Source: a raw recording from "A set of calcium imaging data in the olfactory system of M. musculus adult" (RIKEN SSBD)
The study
The collection is two-photon calcium imaging of the adult mouse olfactory system in vivo (sensory neurons, their axon terminals in glomeruli, mitral/tufted cells). It was made to compare activity during nasal airflow (natural breathing, artificial sniffing or continuous flow) and during odors at several dilutions.

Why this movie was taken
It is one odor trial, butyric acid 1:100 (inferred from the file label), in a tracheotomized mouse with artificial sniffing, one cycle per 0.6 s (inferred). GCaMP3 (brighter when calcium rises) is in mitral/tufted cells, inferred to be dendrites in glomeruli. Both panels show the same 505 x 24 µm strip, 0.66 µm per pixel. Top: gray fluorescence, lightly smoothed. Bottom: blurred dF/F against the 48-53 s mean; black no change, red +30%, yellow +80%, white +150% or more, blue -25%, cyan -50%. Frames are 0.111 s apart, each the mean of 3 scans, covering 48.0-75.9 s of an 81 s recording. Odor lasts 12 s; onset, about 55 s, is inferred, not recorded. No motion or bleaching correction; detector offset not subtracted.

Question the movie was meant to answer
Does fluorescence along the strip change around the odor exposure, and if so where, when, in which direction, and with any relation to the sniff cycle?

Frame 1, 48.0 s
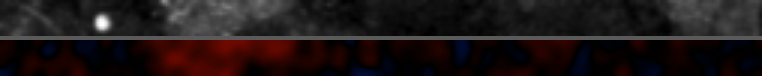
The strip crosses the surface of the olfactory bulb, where mitral and tufted cells spread their apical dendritic tufts inside glomeruli. Each glomerulus collects axons from sensory neurons expressing one odorant receptor, and their glutamate, shaped by local inhibitory interneurons, depolarizes the tufts. Calcium then enters through NMDA receptors and voltage-gated channels, and GCaMP3 brightens. Because sensory neurons in other work also respond to airflow pressure [PMC8007577], each artificial sniff may drive a glomerulus even without odor. Butyric acid will test whether odor adds to, reshapes or suppresses that rhythm.

Two textured patches of labelled neuropil are probably glomeruli: one about 90 µm wide, the other cut off by the far end of the strip. The dim stretch between them holds either little labelled dendrite or dendrites with low resting fluorescence. A compact body about 10 µm across, beside the first patch, could be a labelled soma; its calcium is not clearly changed. Thin processes run beyond it.

Before the inferred odor onset, the first glomerulus is already active: calcium signal across most of it is roughly 10% above its pre-odor mean, while the other patch stays near its own. This local rise could be a sniff-driven peak or spontaneous activity; slow drift or brain movement could also contribute, and one frame cannot separate them.

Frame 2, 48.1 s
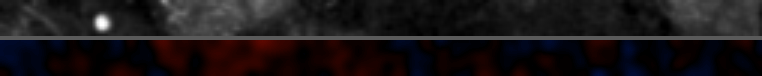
The first glomerulus seems to be losing some of its raised calcium: most of its neuropil has slipped from roughly 10% above the pre-odor mean to about 4%, and one small part is back at the mean. The second glomerulus stays within its own flicker, so the change is probably not a brightness shift shared by the whole strip.

If this is a real decline, the tufts are probably between bursts of sensory input, with pumps and exchangers clearing calcium while GCaMP3 releases it. Purified GCaMP3 at body temperature loses half its signal in roughly 0.13 s once calcium is gone [PMC4630588], so a drop of this size in 0.11 s is plausible, although noise or slight brain movement may account for part of it, especially the patchiness. A sniff-driven rhythm predicts that the same glomerulus will rise again within about five or six frames of its last peak; one downward step cannot show that yet.

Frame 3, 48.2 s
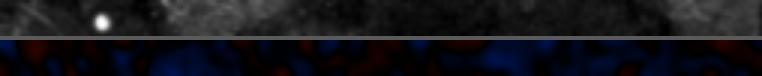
The first glomerulus has now lost the rest of its raised calcium: its neuropil, about 4% above the pre-odor mean a frame ago, sits at or 2–3% below it, lowest in the part nearer the compact body. Two successive falls in the same glomerulus make a real decline more likely than a single noisy step. The tufts are probably in a lull between sensory volleys, with calcium being cleared. Dipping below the mean need not signal inhibition, because a mean taken over a fluctuating signal lies above its troughs.

The second glomerulus still hovers around its mean, so the larger fall remains local. The dim stretch between them also dips in places, but with such low resting fluorescence there, small noise or background shifts produce large fractional changes. The whole fall took about 0.2 s, which GCaMP3 can follow, though slight brain movement could still contribute. A sniff rhythm remains untested until this glomerulus rises again.

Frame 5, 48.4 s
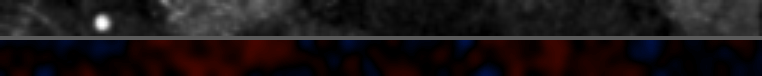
The first glomerulus appears to be refilling with calcium: its tufts stayed about 4% below the pre-odor mean for one more frame, then rose in a single step to roughly 5% above it across most of the neuropil. Sensory axons are probably delivering a new volley of glutamate that depolarizes many tufts almost together, since they share the same receptor-matched input. A rise this abrupt fits calcium entering quickly with each volley.

The recovery comes about 0.4 s after the high first frame, so a peak near 0.6 s would match the sniff cycle. One return, with no peak yet, cannot establish a rhythm.

The second glomerulus remains near its mean, but part of the dim stretch beside it also rises, by about 3%. That makes the change less exclusive to one glomerulus: faint or out-of-focus dendrites may share the drive, or noise and brain movement may contribute.

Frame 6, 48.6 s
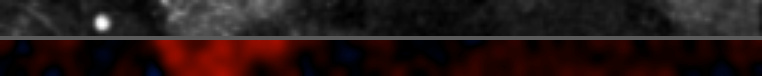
The first glomerulus is now filling strongly with calcium: its tufts climb from roughly 5% to about 15% above the pre-odor mean in one frame, nearly throughout the neuropil and with a clear fall-off at its borders. Fine dendritic features brighten in place, so sideways brain movement is a poor explanation, although movement in depth remains possible. A shared volley from sensory axons is the likely cause, with electrical coupling and glutamate spillover among sister mitral/tufted cells, known from other work, probably helping the tufts rise together.

This high level returns about 0.56 s after the first high frame, close to the 0.6 s sniff cycle. It supports airflow-driven activity before odor, but one interval without a confirmed peak does not prove it.

The second glomerulus and the dim stretch rise only faintly, by 2–3%, perhaps through weak shared drive or out-of-focus signal. The compact body shows no clear rise.

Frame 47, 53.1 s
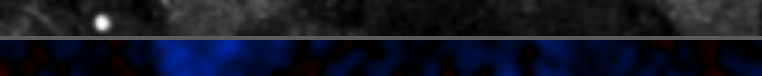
The first glomerulus keeps a steady rhythm, filling with calcium once every 0.6 s, at the period of the artificial sniff. After the strong pulse at 48.6 s, seven smaller ones follow, peaking about 1–7% above the pre-odor mean and sinking 4–9% below it. The latest peak, at 52.8 s, is one of the weakest, and the fall after it reaches about 11% below. With a constant period over many cycles, airflow sensed by the axons' own neurons is a better explanation than spontaneous bursting, although residual ambient odor carried in with each sniff could do the same.

The pulses vary in size, so the drive or its gain changes from sniff to sniff, perhaps through adaptation or inhibition of axon terminals by local interneurons. The dim stretch beside the second glomerulus follows the same rhythm at about 5% from trough to peak and nearly in step, so some dendrites there probably receive airflow drive too. The second glomerulus stays near its mean and the compact body keeps its brightness and position, so uniform bleaching and brain movement are unlikely causes.

This precedes the inferred odor onset, so butyric acid is not the likely cause. Later odor effects must be judged against pulses of this variable size.

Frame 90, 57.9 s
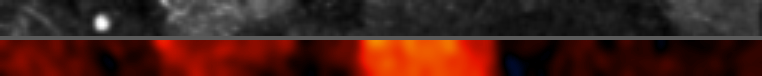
Butyric acid has switched on two glomeruli, probably because the sensory axons of each carry a receptor that it activates. One lies in the dim stretch and was quiet until now, its tufts low in resting fluorescence. Calcium fills an area about 80 µm wide that stops sharply at its edges. It starts at 55.5 s and builds over three sniffs, with peaks of about 33%, 66% and 78% above the pre-odor mean, then pulses every 0.6 s between roughly 40% and 78%. This fits glutamate volleys on each sniff adding up before calcium clears.

The first glomerulus also responds strongly and almost at once: its calcium, pulsing no higher than about 13% just beforehand, jumps to about 42% at 55.9 s and 40% at 56.4 s, then eases to peaks near 30%. Odor therefore probably adds to its airflow rhythm, with early adaptation or inhibition trimming it. Its pulses peak 0.1–0.2 s after its neighbour's, which suggests later sensory input or delay by inhibition.

The thin processes beyond the compact body join about a second later, rising to 5–12% and peaking when the odor glomerulus is low, so they probably belong to cells with another sniff timing. The second glomerulus rises only 4–9%, like its surroundings and without clear pulses, perhaps scattered light or weak drive. The compact body shows no clear rise.

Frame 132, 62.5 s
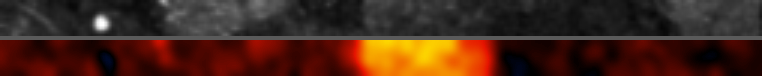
The butyric acid glomerulus is holding its response about 7 s after the inferred odor onset, so its sensory input has not adapted. Its tufts still pulse on this raised level, with peaks of 73–83% and troughs of 40–48% above the pre-odor mean throughout these sniffs. In the latest one they climb from about 45% at 62.1 s to just over 80% at 62.3 s, then ease to about 60%. This fits glutamate volleys arriving with each sniff before calcium has cleared from the last.

The first glomerulus keeps pulses of 23–29% for most of this time, then weakens abruptly: the latest peak reaches only about 11%, from a trough near 2%. Adaptation or lateral inhibition could weaken it; a tissue shift of about half a micrometre that has built up since odor onset could contribute. In cycle after cycle it peaks about 0.17 s later than its neighbour and is lowest near its neighbour's peak. Inhibition from the active glomerulus is possible, as is a different delay in sensory input.

The thin processes beyond the compact body continue their small pulses half a cycle out of step with the odor glomerulus. The second glomerulus holds only a few percent above its mean, and the compact body shows no clear response.

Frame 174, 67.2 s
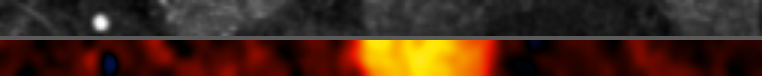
The butyric acid glomerulus is still strongly driven about 12 s after the inferred odor onset, close to the expected odor offset, so its sensory axons and tufts have lost little of their response. Calcium peaks at about 83% above the pre-odor mean until 63.5 s and at 73–77% afterwards, and it sinks to 41–47% between sniffs. Peaks and troughs ease by only a few percent together, so the depth of each pulse hardly changes. No odor-off decline is visible yet.

The first glomerulus is much weaker than at odor onset: its pulses partly recover to 20–22% near 65 s, then fall back to 12–16%, and its troughs return close to the pre-odor mean. It swings from about 16% at 66.7 s to about 3% at 66.9–67.0 s, again lowest as its neighbour rises. Two glomeruli driven by the same odor thus differ in persistence as well as timing, as expected if their sensory neurons differ in receptor sensitivity and adaptation, or if local inhibition weighs more on one. A persistent dip on one flank of the compact body shows slight tissue shift of about half a micrometre, too slow to make the pulses, though it may alter their size.

The second glomerulus stays only a few percent above its mean.

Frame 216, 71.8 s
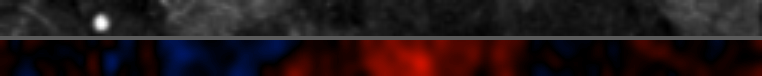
The butyric acid glomerulus has largely switched off. After a last peak near 73% at 67.0 s, its tufts fall to about 31% by 67.6 s and near 20% by 68.0 s, and the strong sniff pulses vanish. This fits the inferred odor offset near 67 s: receptor-matched sensory axons probably lost their odor drive, so the tufts receive little glutamate and clear their calcium. A weak elevation of about 14% persists at 71.8 s, near 20% in its middle. That is too long for leftover indicator signal, so lingering odorant, prolonged input or drift could explain it; glutamate signals that return slowly after odor are known in other glomeruli [PMC8059884].

The thin processes beyond the compact body do the opposite: their calcium rises to about 21% at 67.8 s, roughly twice their pulses during odor, and fades by about 69.3 s. This is an odor-off response, probably release from inhibition; a change in odor or airflow at the valve is another possibility. OFF responses are known in cells around glomeruli [PMC3578271].

The first glomerulus also pulses more strongly just after offset, to 26% at 67.8 s and 15–20% for three more sniffs, then returns to its airflow rhythm, from about 11% above its mean at 71.4 s to 4% below at 71.8 s. Because this continues after its neighbour's pulses collapse, inhibition from that odor response is not needed to produce it.

The second glomerulus settles back near its mean.

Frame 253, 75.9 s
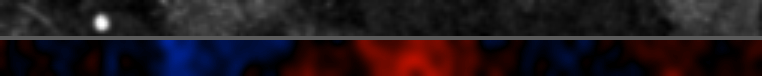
The butyric acid glomerulus has settled into a weak afterglow rather than returning to rest. Its tufts stay about 10–15% above the pre-odor mean and its core near 15–20%, only slightly below the level at 71.8 s, with pulses barely above flicker. That is about 9 s after inferred odor offset, too long for leftover GCaMP3 signal. A little lingering odorant or prolonged firing may keep the core active, or its low resting fluorescence may exaggerate a small drift.

The first glomerulus still follows the airflow rhythm: calcium is low at 75.3 s, peaks about 5% above the mean at 75.6 s, then falls to about 8% below by 75.9 s. This 0.6 s cycle matches the sniff period and again outlasts its neighbour's pulses, so it probably reflects its own sensory input.

The thin processes beyond the compact body stay near their mean, so their odor-off activity is over. The compact body brightens on one flank and dims on the other, so slight sideways tissue shift probably explains the second glomerulus's faint edge rise; its interior is only 1–2% above its mean.

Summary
Sensory axons sharing one odorant receptor converge on a glomerulus, where their glutamate, shaped by local inhibition, drives mitral/tufted dendrites and raises calcium. Before odor, the first glomerulus pulsed every 0.6 s, mostly 1–15% above its mean at the peaks and 4–11% below at the troughs, probably driven by airflow. Part of the dim stretch followed the same rhythm more weakly.

The odor glomerulus, dim at rest, switched on at about 55.5 s and built over three sniffs to peaks near 78%. It then pulsed between about 40% and 75–83% until about 67.2 s. That lasts about 12 s, matching the odor period, and its mean level did not fall, so its axons probably carry a butyric-acid-sensitive receptor with little adaptation. The first glomerulus also jumped at odor onset, to about 42% at 55.9 s, then weakened to peaks of 11–22% after 62 s. Thin processes beyond the compact body pulsed weakly half a cycle out of step with the odor glomerulus, then rose to about 21% at 67.8 s, just after odor ended. Most of the odor glomerulus's response collapsed within about half a second, leaving a weak elevation to 75.9 s. The second glomerulus held only a 3–9% rise, like its surroundings.

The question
Yes, for three places. The odor glomerulus rises from about 55.5 to 67.2 s, with pulses every 0.6 s and no comparable rise beforehand. The first glomerulus, already pulsing at the sniff period, gains a strong onset response several times larger than most of its earlier pulses, and its pulses shift about 0.1 s later in the cycle. The thin processes rise weakly during odor and most strongly at its end. All three changes recur in the three other butyric acid trials of this field, including the off response (14–24%), so they are unlikely to be chance drift. The tissue shifted by about half a micrometre, too slowly and too little to make these pulses. No sustained odor suppression is established. Sniff locking is inferred from period, since neither airflow nor odor valve was recorded here. No clean-air trial was available, so odor is not separated from any flow change at the valve, and the unsubtracted detector offset makes the percentages unsafe for comparing glomeruli.

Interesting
1. During odor, the first glomerulus peaks about 0.17 s after the odor glomerulus, repeatably across four trials. Receptor-specific input delays or lateral inhibition could cause this; other work found that suppression of mitral/tufted calcium usually follows reduced glutamate input, with little sign of lateral inhibition [PMC8059884]. Confidence is high for the lag, low for its cause. Image glutamate and calcium together with recorded airflow, then block inhibition locally.

2. The thin processes respond most when odor stops. They may be released from inhibition, or sense a flow change as the valve switches. OFF responses are known in cells around glomeruli [PMC3578271]. Confidence is high for the event, low for its cause and for which cells own the processes. Vary odor duration and add clean-air valve switches.

3. Two responding glomeruli differ in persistence: one holds its level for 12 s, while the first glomerulus's mean elevation roughly halves. Receptor adaptation or presynaptic inhibition could explain the fall. Confidence is high for the difference, low for the cause. Image sensory axon terminals separately over a range of dilutions.

4. Weak calcium elevation persists about 8 s after the collapse, strongest in the core. Lingering odorant, prolonged input or drift could explain it. Confidence is high for the elevation, low for its being neural. Repeat with a photoionization detector and motion correction.

